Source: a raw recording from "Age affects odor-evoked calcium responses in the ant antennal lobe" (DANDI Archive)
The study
The authors image odour-evoked calcium in the antennal lobe of living clonal raider ants (Ooceraea biroi) about two weeks old (nurse-like) or two months old (forager-like), to ask whether odour coding differs with age. Ants receive five general odorants, two alarm pheromones or paraffin oil solvent; odours are at 3% or 48%.

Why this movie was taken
It is one of many trials, a 61-day-old worker given 3% ethanol, a general odorant. GCaMP6s (brighter when calcium rises) is in Orco-positive olfactory sensory axons in the glomeruli. Right antennal lobe, two-photon; up is lateral, right anterior. Top row: mean of 4 planes 25-70 µm deep; bottom: 4 planes 85-130 µm. Left: fluorescence, contrast set per row. Right: dF/F against the first 3 volumes (dark grey none, brighter a rise, black a fall), smoothed. 40 volumes, 1.21 s apart, 0-47.18 s; odour triggered 2.4-7.4 s. Pixels 0.385 µm. Only 8 of 33 planes are used, so some glomeruli are missed. Each plane is aligned in x and y only; depth shifts can cause flicker or mottling, and bleaching slow dimming; neither is corrected.

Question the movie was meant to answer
Does fluorescence in the antennal lobe change around the ethanol stimulus, and if so where, when and for how long?

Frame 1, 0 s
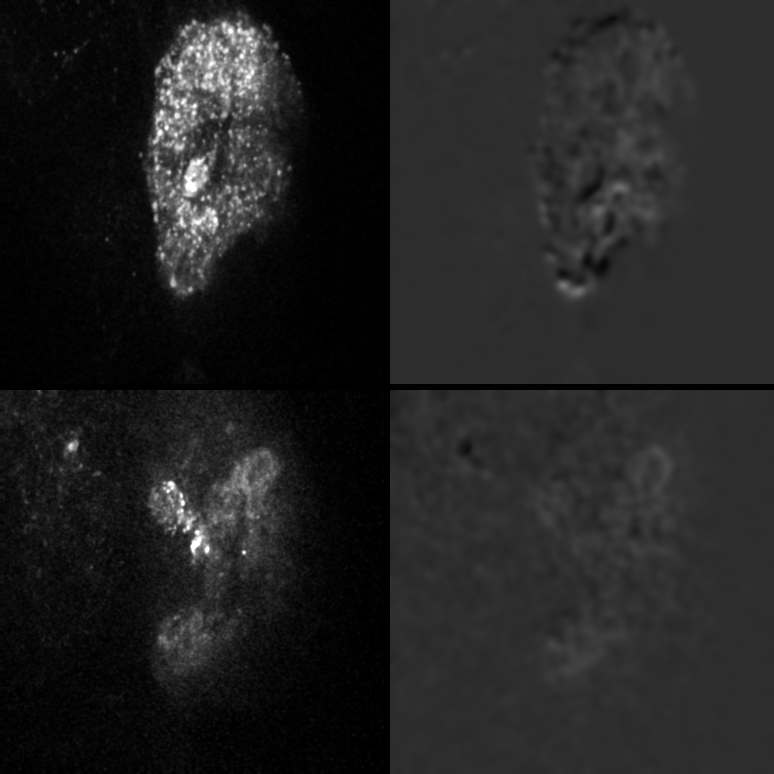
The ant's antennal lobe is the first relay for smell. Each olfactory sensory neuron in the antenna typically expresses one main odorant receptor, which works with Orco as a ligand-gated cation channel, and neurons sharing a receptor send their axons to the same glomerulus, out of about 500 in this species. Spikes arriving there open calcium channels in the terminals, driving transmitter release onto projection and local neurons. GCaMP6s sits in these Orco-positive axons, so it reports sensory input rather than the lobe's output. The trial asks which glomeruli, if any, 3% ethanol recruits in an old, forager-like worker.

The lobe is now at rest, before the odour trigger. Its shallow neuropil is densely filled with punctate fluorescence, probably axon varicosities, and a compact, brighter patch toward the medial half may hold more axons, more indicator or higher resting calcium. Deeper, labelled input is sparser: a granular posterior cluster, a rounded anterolateral glomerulus with a brighter rim, and a diffuse medial one. That rim fits terminals concentrated in the glomerular cortex, as in other Hymenoptera. No glomerulus shows a convincing calcium rise; this volume belongs to its own baseline, and the paired bright and dark edges at the shallow medial tip suggest slight tissue movement.

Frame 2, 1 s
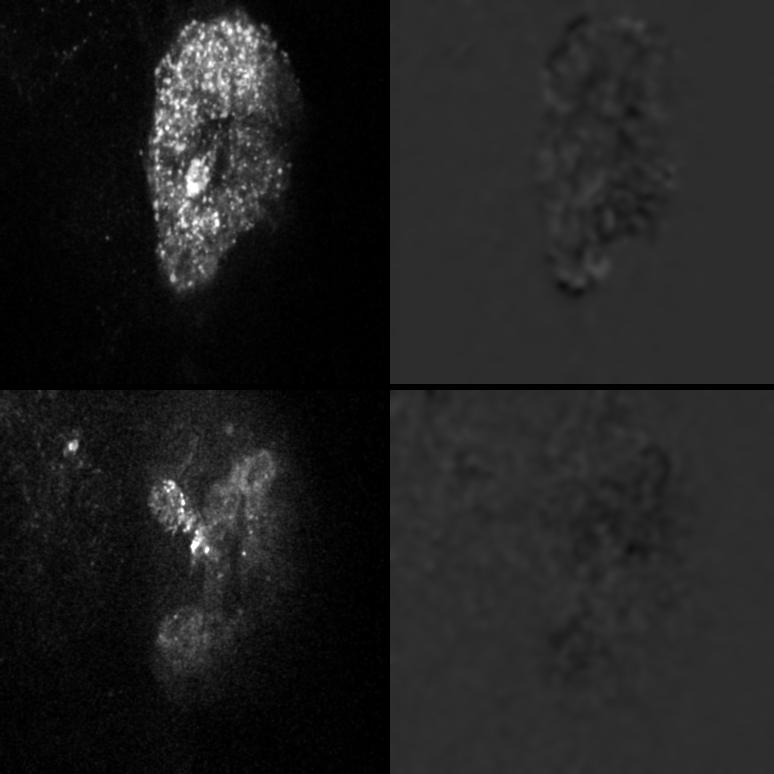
The sensory axons remain at rest: the odour has not yet been triggered, and no glomerulus in either depth range gains calcium over this interval. The shallow varicosities, the compact bright patch and the deeper glomeruli keep their pattern. At the medial tip of the shallow neuropil, the outer edge swings from an apparent rise to a fall while tissue just inside does the reverse. Calcium entering terminals should brighten a glomerulus as a whole, so these paired, reversing edges strengthen the earlier reading of tissue movement, probably from the living ant's muscles or haemolymph pulsation.

The deep anterolateral glomerulus also goes from a faintly bright rim to a faintly dark one. A small change in spontaneous input is possible, but a depth shift is at least as likely, and since both volumes help define the baseline, some opposite-signed deviation is expected. An ethanol response would have to exceed this flicker, fill a glomerulus and persist across volumes.

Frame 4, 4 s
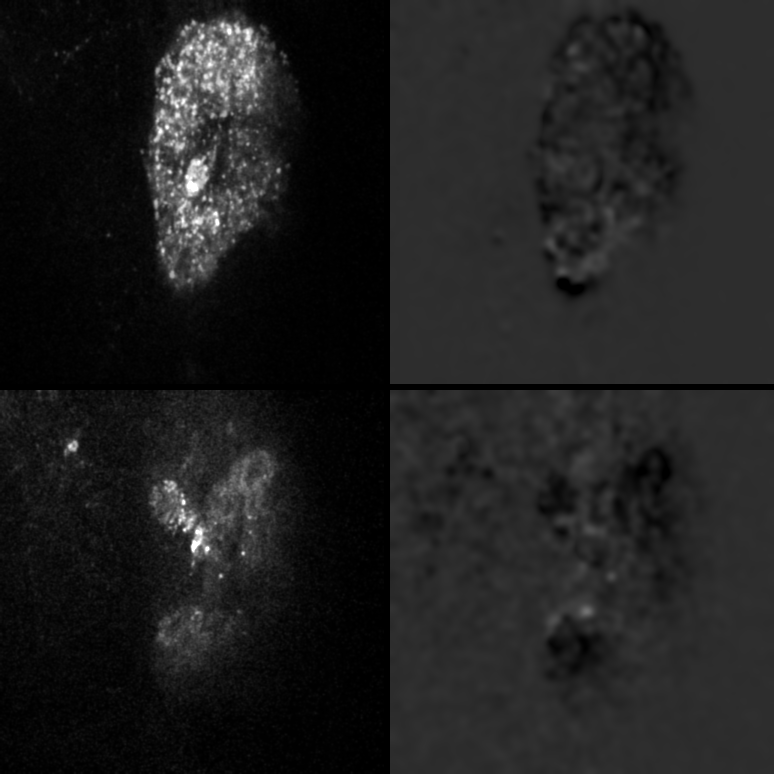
Just over a second after the odour trigger, the sensory axons show no convincing ethanol-evoked calcium rise: no glomerulus at either depth brightens as a whole. Instead, three deep structures lose signal together, namely the medial glomerulus, the anterolateral one and the posterior granular cluster. The medial one also gains a small bright spot on its lateral border, and the outer edge of the shallow medial tip darkens further.

Tissue movement, probably partly in depth, explains this best, because the falls are shared across separate glomeruli, come with bright edges, and extend to mottling in tissue posterior to the lobe. The odour valve or the ant's own reaction could have set off the movement. Real suppression is possible: an odorant can lower a neuron's resting firing, and in other insects GABAergic local neurons inhibit sensory terminals, but a single volume cannot show it. A late calcium rise also remains possible, since odour delivery and GCaMP6s both add delay.

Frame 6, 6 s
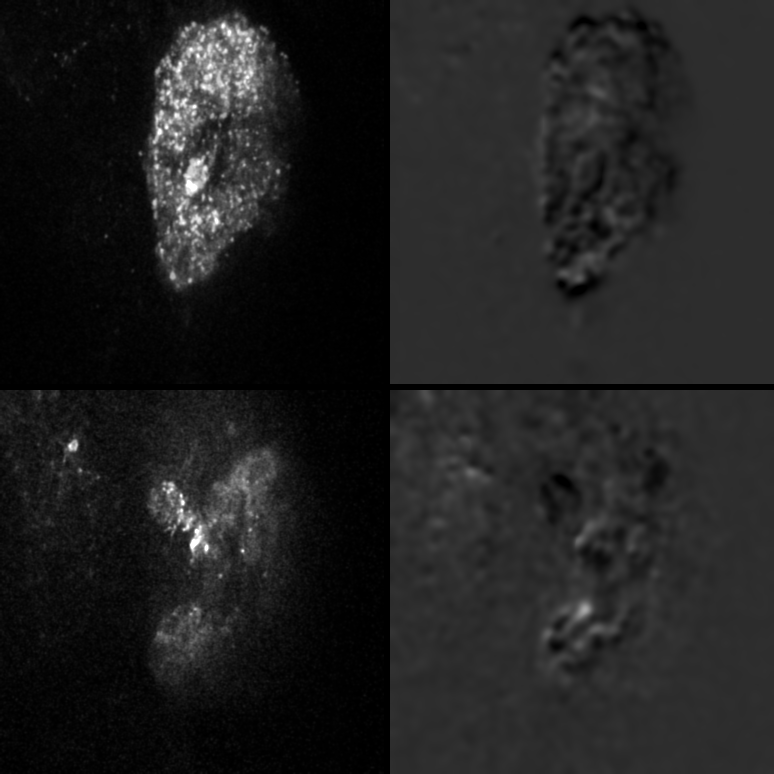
The sensory axons still show no convincing ethanol response more than 3 s into the odour window, when a strong calcium rise would probably be detectable with GCaMP6s. No glomerulus brightens as a whole beyond its resting level. The three deep structures also stop changing together: the medial glomerulus goes from a broad fall to interleaved bright and dark ridges, with its average back near baseline, the anterolateral one partly recovers, and the posterior granular cluster stays low. This weakens the case for a shared inhibition of the terminals.

A shift in depth fits better. The anterolateral glomerulus recovers along its rim while its core stays low, as if cut at another level, and fine processes posterior to the lobe come into view. The shallow neuropil gains dark margins along its lateral edge as the fall at its medial tip shrinks.

The spot on the medial glomerulus's lateral border has persisted and strengthened over three volumes. Local calcium entry there is possible, but the adjoining dark ridges make displaced axon terminals likelier.

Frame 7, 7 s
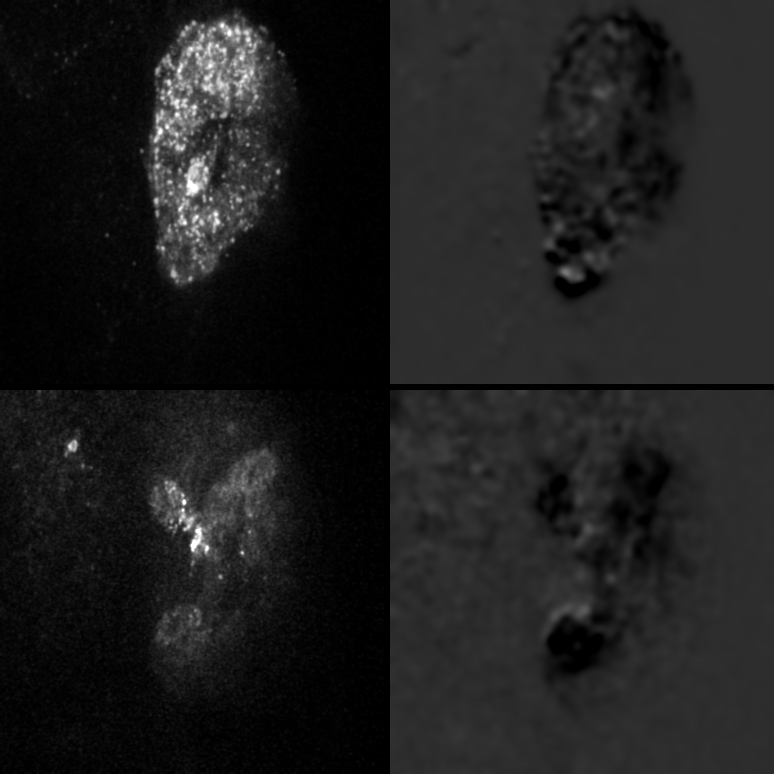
The sensory axons still show no convincing ethanol-evoked calcium rise near the end of the odour window, yet the three deep structures fall together again, each to roughly a fifth below baseline. The medial glomerulus changes most, with its ridges giving way to a broad dark disc. That loss is uneven, about 30% across its middle and medial parts but slight along its lateral side.

The return of a shared fall keeps inhibition of the terminals possible, but the anatomy still favours movement, probably in depth. The medial glomerulus looks smaller and more clearly rimmed, its medial part has faded, and the fine processes posterior to the lobe have largely dropped out of view. The shallow medial tip likewise darkens at its outer edge and brightens just inside, as if that tissue had shifted laterally.

The spot on the medial glomerulus's lateral border has weakened and spread into a crescent, which fits displaced terminals better than local calcium entry. Suppression by ethanol would need to persist without these changes in shape.

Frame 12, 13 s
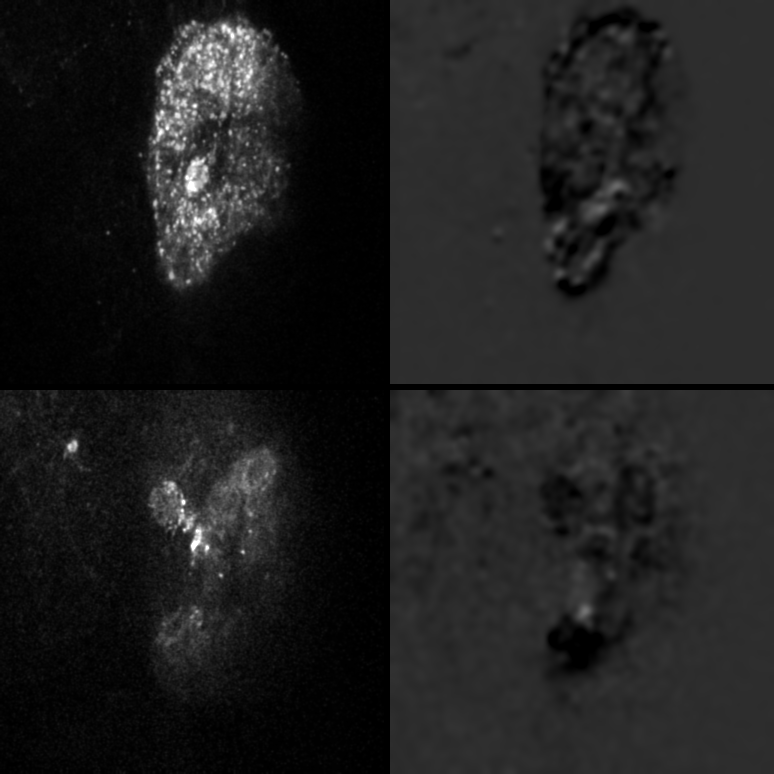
The sensory axons show no convincing calcium rise after the odour window closes at 7.4 s: no glomerulus brightens as a whole, so there is no sign of a late or offset response to ethanol in these planes.

The medial glomerulus stays low throughout this interval and is lowest near 11 s, while the anterolateral glomerulus returns almost to baseline by 13 s and the posterior granular cluster recovers only slightly. Lingering suppression of some receptor neurons is therefore possible. However, the spot on the medial glomerulus's lateral border becomes compact again beside the fall, then weakens, so sustained displacement of the terminals is likelier.

Near 13 s the shallow neuropil shifts abruptly. Bright and dark streaks appear across its medial half, and the dark gap beside the compact patch changes shape. The deep anterolateral glomerulus regains a clearer rim at the same time, which suggests that the lobe moved in depth, probably through the ant's own movement rather than odour-driven activity.

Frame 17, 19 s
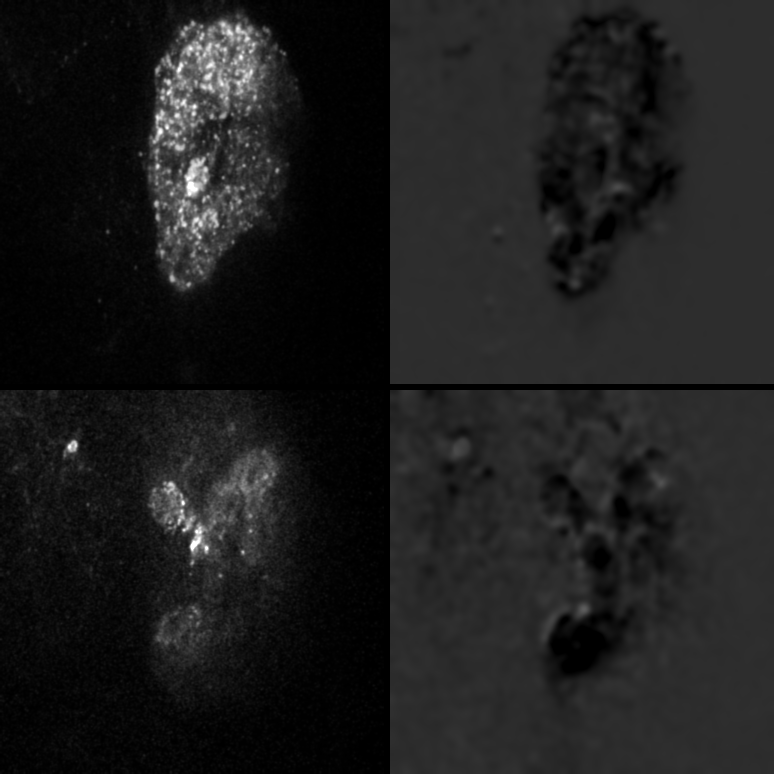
The sensory axons still show no convincing ethanol-evoked calcium rise almost 12 s after the odour window closed. The medial glomerulus partly recovers near 15 s, darkens at 16 s, then drops further at 19 s, when it once more looks small and rimmed, as at 7 s. As then, the loss lies mainly in its middle and medial parts. A similar fall and shape without odour suggest that the lobe is returning to a similar depth, which weakens the case for suppression by ethanol.

The deep structures also fall out of step: at 15 s the posterior granular cluster stays low as the medial glomerulus recovers, but by 18-19 s the cluster eases while the medial glomerulus deepens. The anterolateral one has meanwhile returned close to baseline and gains a bright outer edge that later borders a dark interior. Uneven tissue displacement explains this better than one shared inhibition of the terminals.

A small labelled structure posterior to the lobe brightens slightly from about 15 s. Its identity is unclear, and adjacent dark spots again favour displacement. In the shallow neuropil falls outnumber rises, so bleaching may contribute.

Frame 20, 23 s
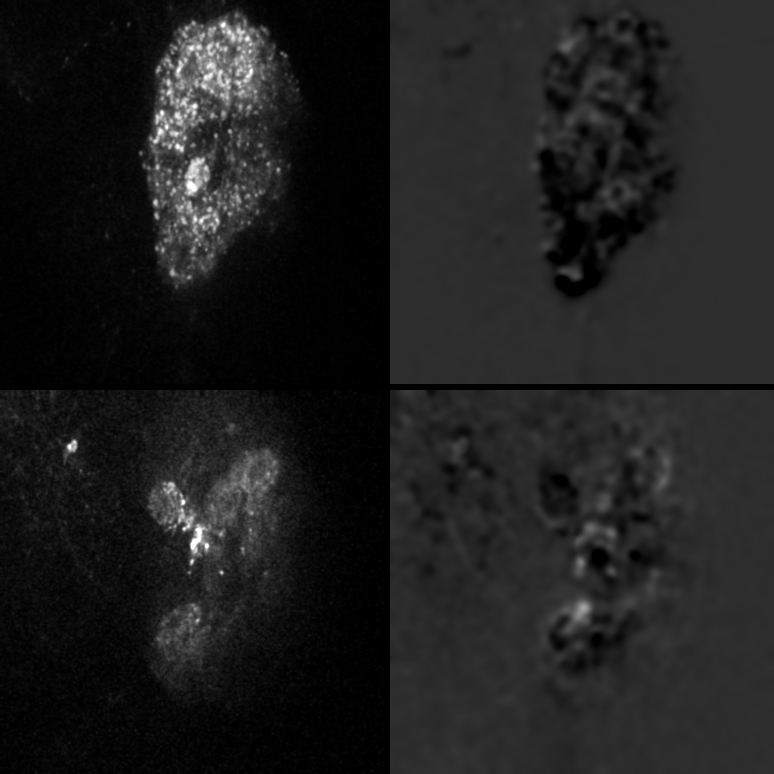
The sensory axons still show no convincing response to ethanol almost 16 s after the odour window, and the deep glomeruli now change in opposite directions. The medial glomerulus stays low at 21 s, then recovers in patches by 23 s as it again looks broader and more evenly filled. The posterior granular cluster instead darkens, while the anterolateral glomerulus partly recovers inside a bright outer edge. Inhibition shared across the lobe should not reverse in one glomerulus as it deepens in another, so uneven displacement remains likelier.

The bright clump of labelled processes beside the posterior cluster gains a broken bright border around a dark core, as expected if its axons shifted or changed depth. The spot on the medial glomerulus's lateral border strengthens too, but only as the whole glomerulus changes shape.

In the shallow neuropil, the medial tip darkens from 21 s and streaks spread abruptly at 23 s, while the gap beside the compact patch widens. This resembles the jump near 13 s and suggests another movement of the lobe, probably by the ant itself.

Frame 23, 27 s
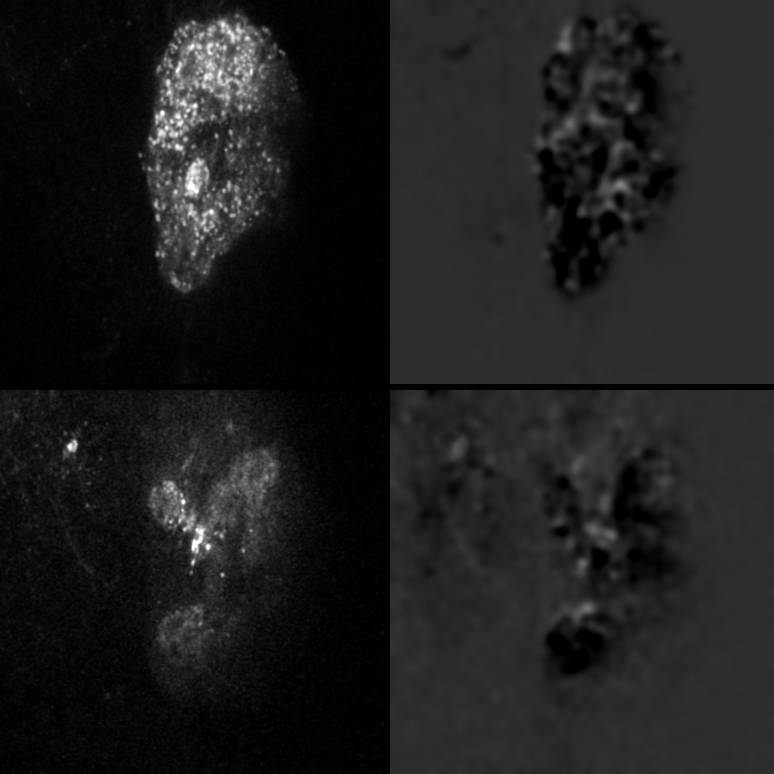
The sensory axons still show no convincing response almost 20 s after the odour window, and the deep glomeruli again change out of step. The medial glomerulus stays patchy at 24 s, darkens at 25 s, then falls further at 27 s, by about a third in its medial part but hardly at all along its lateral side. The anterolateral one also dims, mostly along its posterior side, as its bright outer edge fades, while the posterior granular cluster recovers slightly.

Such a lopsided loss is easier to explain by movement than by inhibition of a whole receptor-neuron class. A long, fine process posterior to the lobe stands out at 24 s, and a faint rounded profile, probably another glomerulus, shows anterior to the medial one at 24 s and is lost by 27 s. The anatomy differs from that at 7 s, so the lobe is not simply returning to the same depth; the tissue probably moves unevenly.

In the shallow neuropil, streaks deepen abruptly at 27 s and the compact patch narrows, which suggests another movement. Falls still outnumber rises, so bleaching may add to them.

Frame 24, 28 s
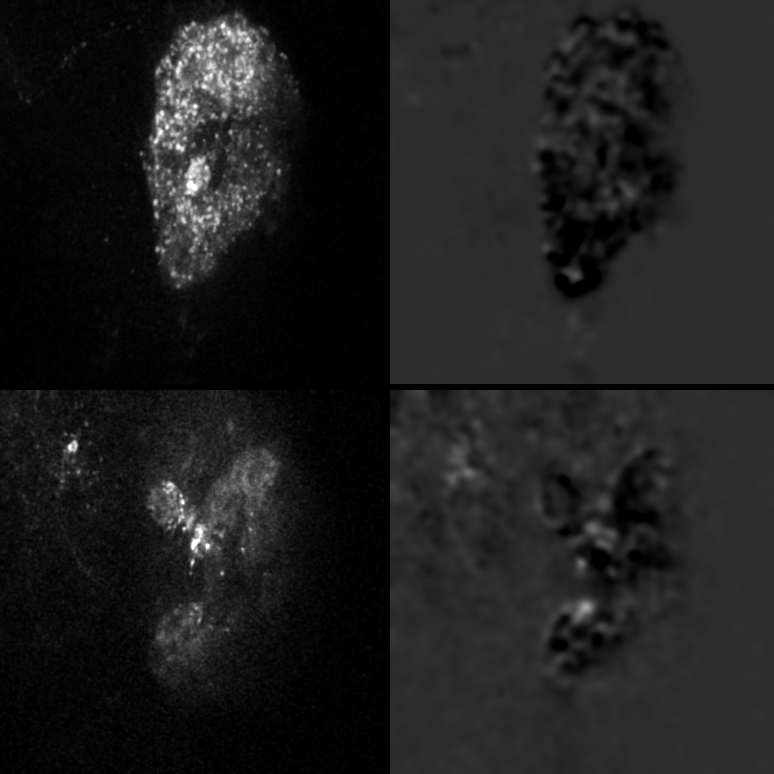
The sensory axons still show no convincing response to ethanol about 21 s after the odour window; instead the lobe appears to move again. Within one 1.2 s volume, the medial glomerulus goes from a broad dark disc to separate dark patches, its medial part recovers most of its loss, and its labelled area again looks broader and less rimmed, as at 23 s. The spot on its lateral border strengthens as that shape returns. Renewed firing could restore calcium this fast, but it would not by itself redraw the glomerulus's outline, so displacement, probably in depth, remains likelier.

The posterior granular cluster supports this: its interior recovers while a dark ring remains, as if its outline had shifted or been cut at another level. Posterior to the lobe, puncta come into view around the small labelled structure. The shallow medial tip retracts slightly laterally, leaving a dark outer edge with a brighter patch just inside. Falls still dominate the shallow neuropil, but its streaks soften while its average signal stays about 11% below baseline, so this volume brings rearrangement rather than a further loss.

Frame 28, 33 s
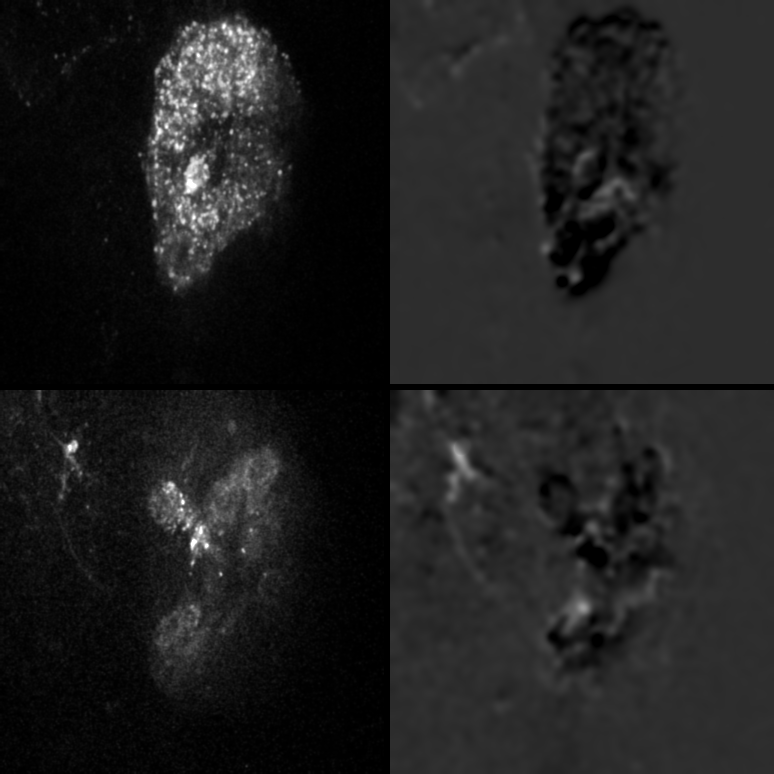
The sensory axons still show no convincing response to ethanol 25 s after the odour window. Instead, the lobe appears to drift to a new depth over several volumes, with different anatomy coming into view. The small labelled structure posterior to the lobe brightens to about 31 s and then nearly holds, resolving into a branched form whose arms reach toward the long, fine process already seen nearby. Calcium entering this structure could reveal its branches. However, a beaded process posterior to the shallow neuropil, visible at the start and faint by 27 s, also brightens again, and the faint rounded outline anterior and medial to the deep bright clump becomes clear by 33 s. Displacement explains all three more simply; the branched structure's identity remains uncertain.

The medial glomerulus supports this: its bright border spot extends inward as a streak between dark patches by 30 s, while a small loop becomes clearer there. In the shallow neuropil, a ring-like profile emerges medial to the compact patch. The lateral mottling softens by 33 s although the mean signal there barely changes, so terminals have probably shifted rather than regained calcium.

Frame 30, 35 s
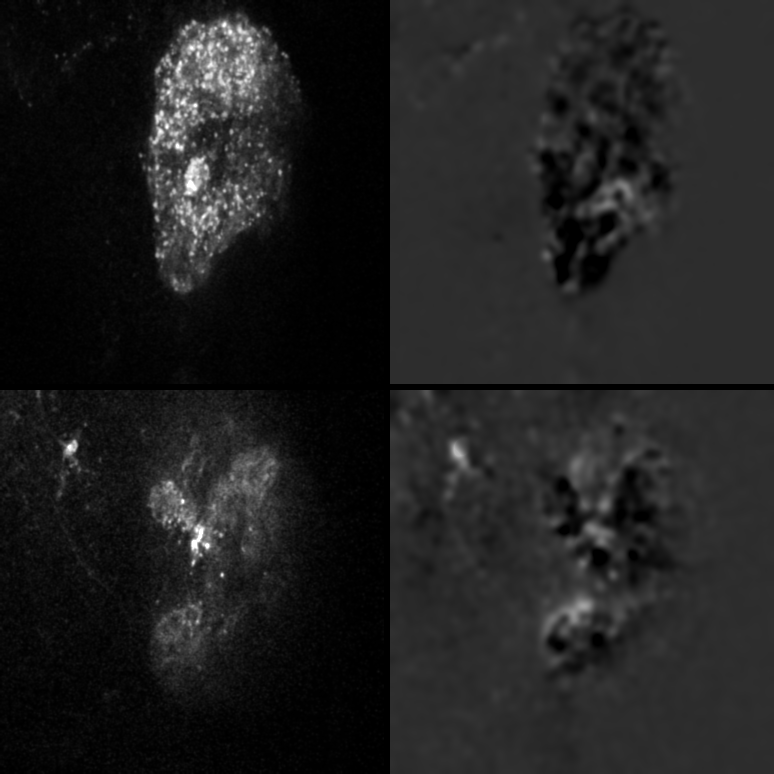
The sensory axons still show no convincing response to ethanol almost 28 s after the odour window; instead, the lobe probably shifts in depth again. Little changes at 34 s beyond a bright outer edge on the anterolateral glomerulus and a clearer rounded outline near the deep clump. By 35 s that outline fades. The branched posterior structure dims slightly but keeps its arms and the faint long process, and the beaded process posterior to the shallow neuropil also remains. A fading outline beside persistent processes suggests uneven displacement rather than a return to the earlier position.

At 35 s the anterolateral glomerulus also loses contrast between its rim and core, and faint labelled strands between it and the posterior cluster brighten by about a fifth. Spontaneous input there is possible, but the timing favours newly exposed axons. The medial glomerulus averages slightly above baseline, but gains a bright arc around dark patches rather than brightening evenly, so its terminals have probably shifted too.

